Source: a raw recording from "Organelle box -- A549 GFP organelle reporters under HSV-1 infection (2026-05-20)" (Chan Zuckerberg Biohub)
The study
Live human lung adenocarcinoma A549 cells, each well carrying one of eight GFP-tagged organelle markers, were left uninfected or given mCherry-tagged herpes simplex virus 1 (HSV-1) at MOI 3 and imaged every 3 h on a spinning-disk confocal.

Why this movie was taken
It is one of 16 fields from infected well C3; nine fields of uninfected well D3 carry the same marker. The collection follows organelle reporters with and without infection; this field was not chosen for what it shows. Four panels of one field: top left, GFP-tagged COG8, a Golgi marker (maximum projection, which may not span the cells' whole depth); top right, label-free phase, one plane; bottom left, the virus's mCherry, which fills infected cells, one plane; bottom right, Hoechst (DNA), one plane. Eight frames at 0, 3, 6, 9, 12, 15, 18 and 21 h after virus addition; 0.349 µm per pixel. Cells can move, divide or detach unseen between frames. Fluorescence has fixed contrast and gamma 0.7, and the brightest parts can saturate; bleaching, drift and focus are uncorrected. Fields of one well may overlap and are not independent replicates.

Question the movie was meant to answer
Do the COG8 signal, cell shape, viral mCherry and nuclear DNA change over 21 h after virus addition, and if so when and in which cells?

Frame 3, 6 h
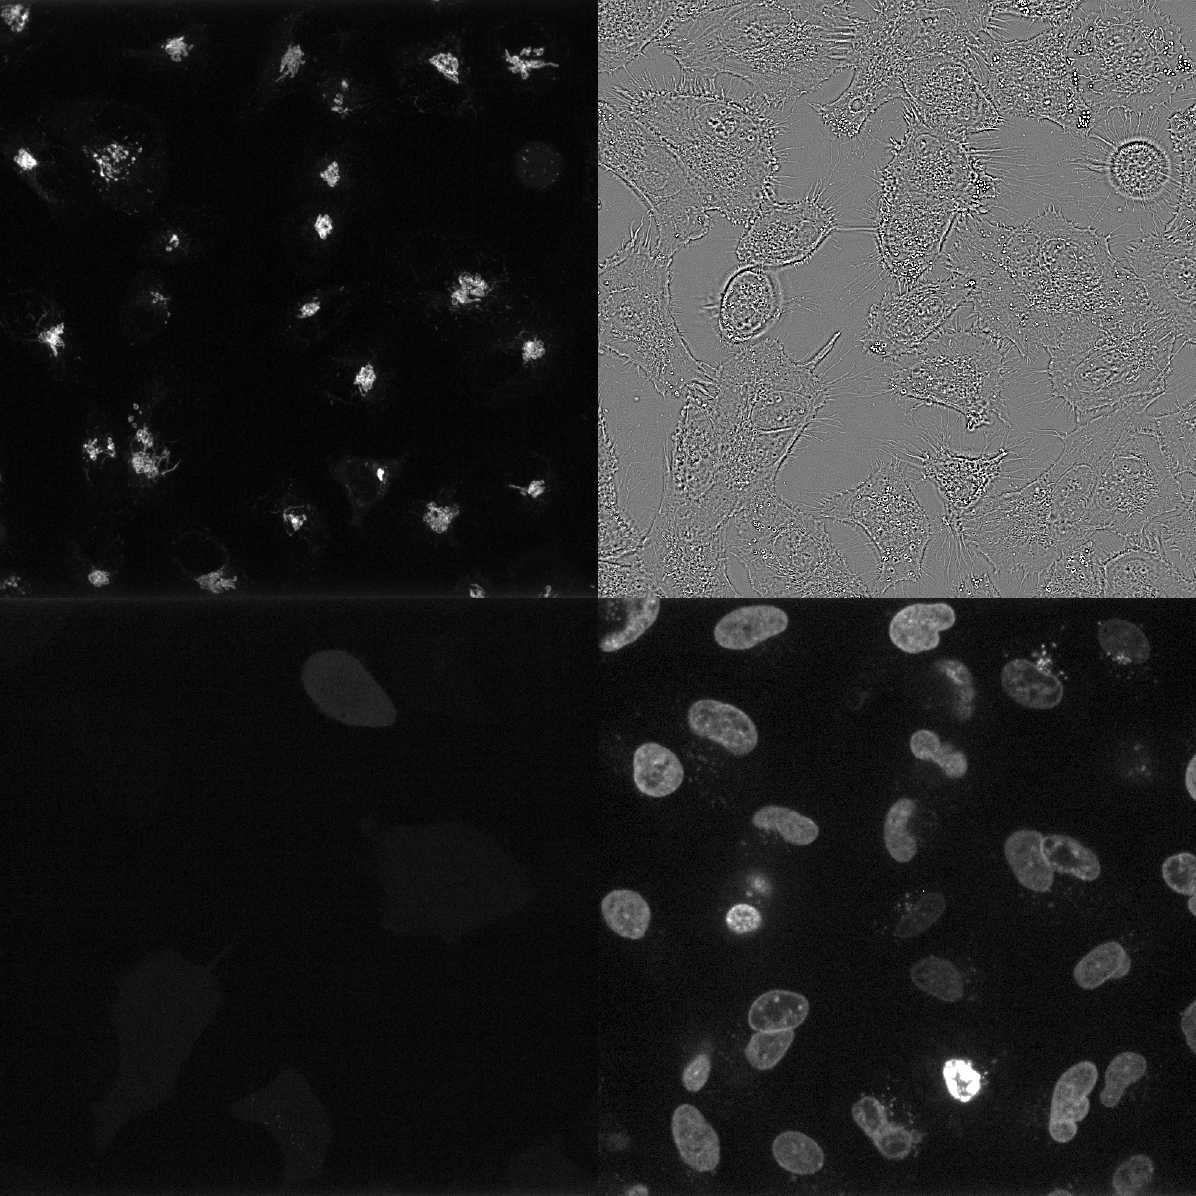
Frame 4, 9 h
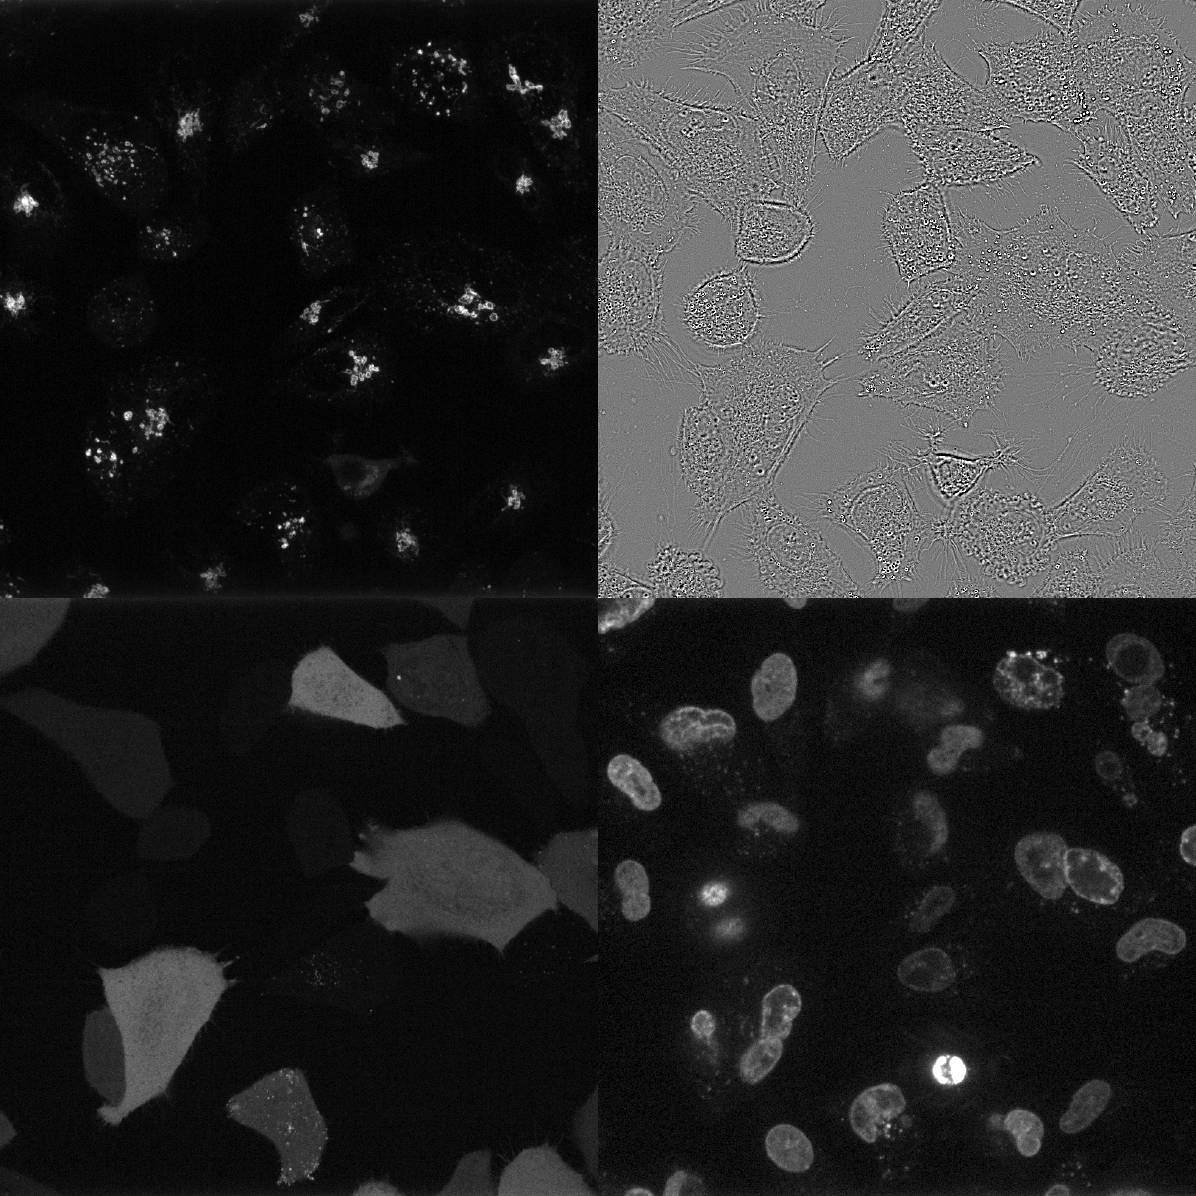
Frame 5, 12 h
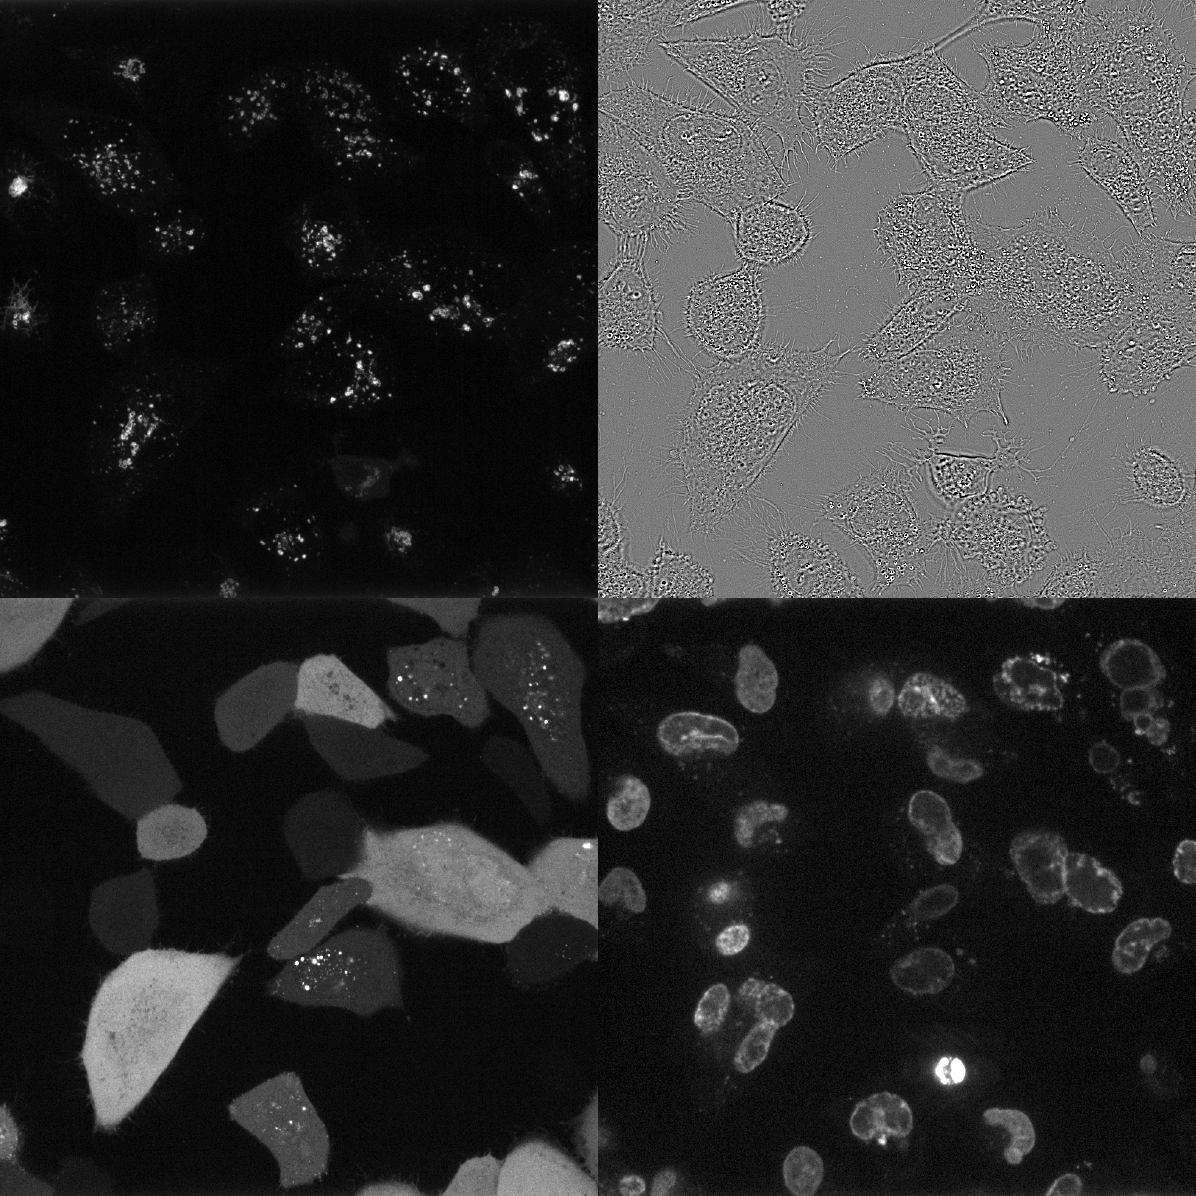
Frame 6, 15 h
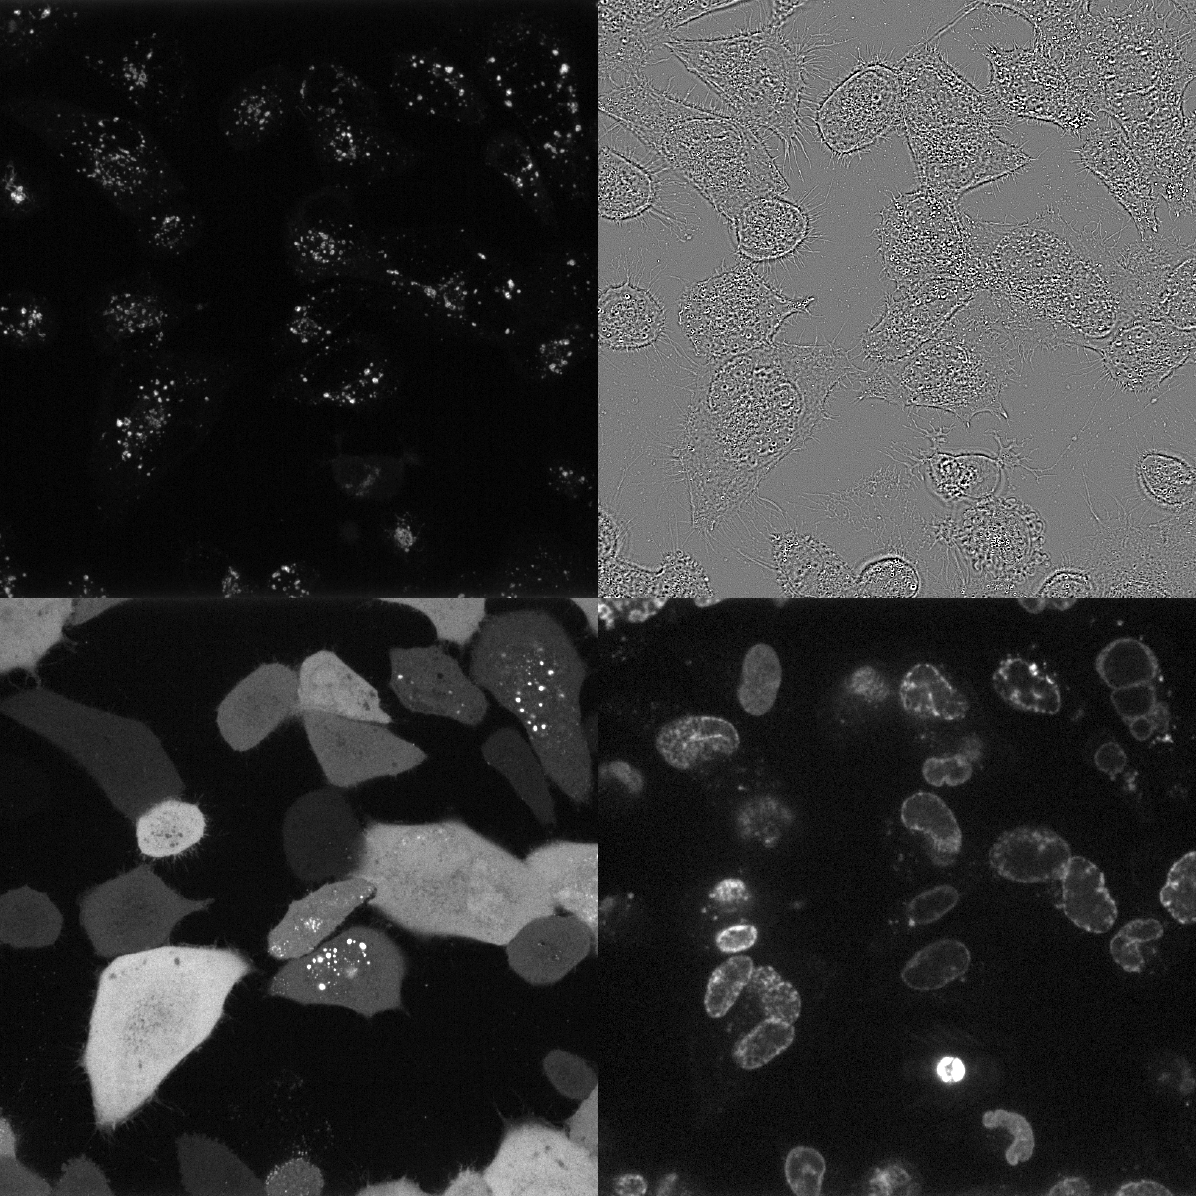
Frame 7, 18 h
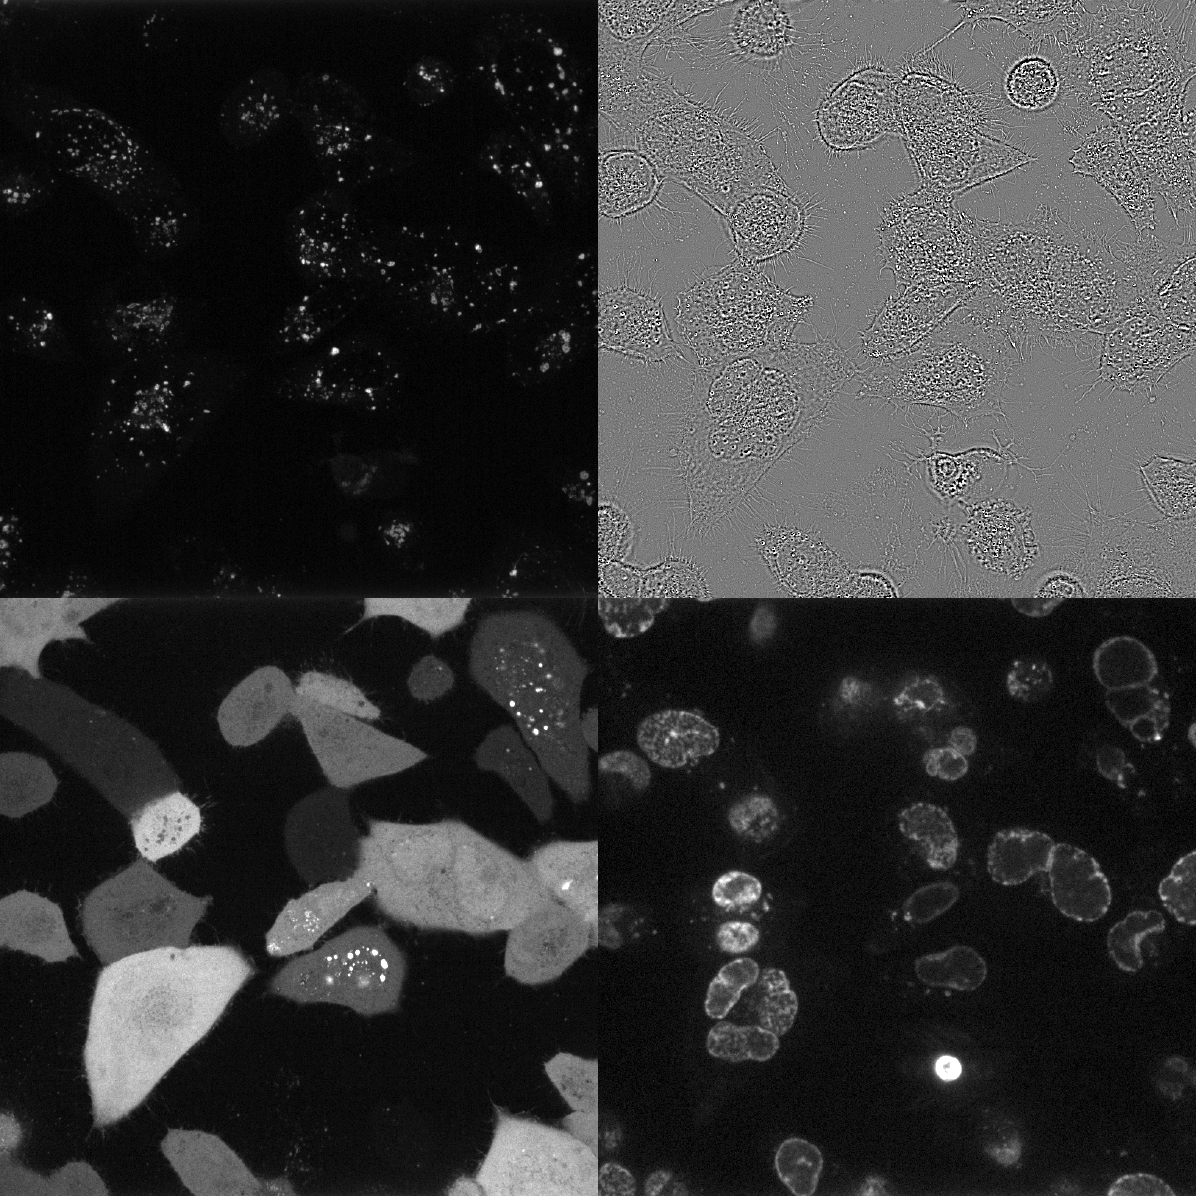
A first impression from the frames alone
Golgi breakup is uncoupled from viral reporter level. Frames: at 6 h the large cell's COG8 is already in puncta while its mCherry is barely above background. Another trace-positive cell keeps its ribbon, and the much brighter binucleate body still holds clustered COG8 at 9 h. The large cell stays among the dimmest at 21 h although its nucleus becomes rimmed. Knowledge: HSV-1 Golgi fragmentation is usually described as late. Inference: either an early or incoming viral protein is enough to break the ribbon, or this cell transcribes the reporter poorly. Its ribbon was unusually extended beforehand, so it may also have been easier to break.

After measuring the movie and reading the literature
Dim reporter, early Golgi breakup in one cell
One large virus-infected cell broke up its Golgi while its viral red signal was still very faint; in four fields some loosening of the Golgi at faint signal was fairly common, yet breakup still went loosely with the signal, so this looks like ordinary cell-to-cell variation whose cause was not tested.

Cause and mechanism are untested here: no stage marker, inhibitor or fine time course exists. One large cell is the evidence for the original claim.

A549 cells normally keep their Golgi as one ribbon, and herpes simplex virus 1 breaks it up. In this cell COG8 is mostly one piece at 0 and 3 h (0.63, 0.79 of the signal), 13 pieces at 6 h and 23 at 9 h. Its cytoplasmic mCherry at 6 h is 2.7 against background 0.31 +/- 0.42, and less over the nucleus (1.4). An equally faint cell (3.6) has one piece; a binucleate (10.5) is nearly one mass. The contrast is short: the faint cell is punctate at 9 h, and the binucleate is compact but in 5 pieces.

"Uncoupled" is too strong, and so is "coupled". Pooled over four infected fields, mCherry and piece number correlate at 6 h (0.48, n=93) and 9 h (0.34, n=87), then not from 18 h; field by field this is below p=0.05 in 2 of 4 and 1 of 4. At 6 h a loosely broken Golgi is seen in 3/52 negative, 8/20 trace, 1/9 intermediate and 5/12 bright nuclei. Loosening at trace reporter is thus fairly common, with no steady rise. Lasting breakup occurs in 17 of 186 tracked windows in C3 and 0 of 227 in two uninfected movies, so infection is the likely driver.

One candidate for the scatter is reporter ceiling. The large cell levels off near 50 units, the binucleate near 350. Scaled to plateau, the large cell is ahead of the binucleate at 6 h, but against the faint cell the order depends on where mCherry is sampled. Over 49 tracked nuclei scaling helps in only 1 of 6 tests, and individual nuclei contradict it. I hold it as an inference.

Prior Golgi shape is a weaker candidate. A very large C_3_6 cell was in 26 pieces at 0 h, and D3_8 has two permanently broken large cells, so large-cell puncta alone do not show virus; but large nuclei did not convert more often (2/56 vs 15/130).

Projection could flatten or merge Golgi pieces and single-plane mCherry may under-read a cell, but neither easily turns a ring into puncta that persist 15 h. The nearest opened paper already shows early-stage cells with clustered or dispersed trans-Golgi at one time point; late breakup and variable viral expression are known. What is left is a live, single-cell COG8 example in A549, of low interest.

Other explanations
(1) Stretched Golgi in large cells breaks more easily (about 15%; can coexist). For: loose COG8 in large cells before infection or without it. Against: lasting conversions in 2 of 56 large-nucleus windows vs 15 of 130 smaller in C3, and 0 of 38 large in D3; a D3_4 ring stays joined 6-18 h (0.73-0.99), though 0.46 at 21 h. The tracker misses the large cell itself, so this is weak.
(2) Early or incoming viral protein breaks the ribbon independently of reporter level (about 15%). For: 8/20 trace-positive nuclei loosely broken at 6 h, no steady rise with mCherry; two 9 h nuclei strictly broken at mCherry 4.9 and 1.4. Against: only 3/52 negative nuclei at 6 h; the large cell is intact at 3 h. Reporter promoter is unknown, so trace mCherry does not date the infection; this is not separable from the best explanation.
(3) Mitosis, focus, bleaching or projection (about 5%). Against: interphase nucleus in every frame, puncta last 15 h, neighbours sharp, COG8 peak 194 at 6 h.
(4) Wrong cell linked between 3 and 6 h (about 3%). Against: it is the only scored nucleus within 75 px of its position at each of 0-9 h, area 3163, 3867, 3072, 3185 px.

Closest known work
Nearest: PMC9262197 (opened): U2OS, MOI 3, 6 hpi; cis-Golgi clustered in early-stage, dispersed in late-stage cells of one time point; TGN46 'both clustered and dispersed' at early stage with low late reporter; cells progress at different rates. What is left: COG8, A549, the same living cell followed, with no mechanism.
PMC7948757 (opened at passages): timestamp HSV-1 in HFF; Golgi compacts in stages 1-3, fragmented in 12 of 12 stage-4 cells. Same: breakup tied to stage. Differs: fixed-cell staging, late-gene mCherry.
PMC5572415 (opened at passages): neurons, over 60% fragmented at 8 hpi, only in ICP8-positive cells, Src-dependent; cites Campadelli 1993 (not opened).
PMC10374626 (opened at passages): heterogeneous single-cell infection; viral expression does not correlate with cell size (HeLa).
PMC6570482 (opened at passages): extreme variation in HSV-1 gene expression.
No COG8/HSV-1 paper in one search.

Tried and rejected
MCherry as noise in the large cell: rejected in its cytoplasm, weaker over the nucleus (1.4). Complete uncoupling: not supported, since negatives are rarely broken (3/52), but a graded link is not supported either (1/9 in the 5-15 band), nor is the link significant in every field. Share-of-plateau as full explanation: rejected for the large/faint pair. C_3_6 large cell as a clean second case: rejected, 26 pieces at 0 h. Large cells as more fragile: not supported (2/56 vs 15/130). Area dilution alone: rejected. Scorer limits: strict score misses the large cell at 6 h, calls some D3 nuclei fragmented (4-15%), and counts nuclei that share a cell separately.

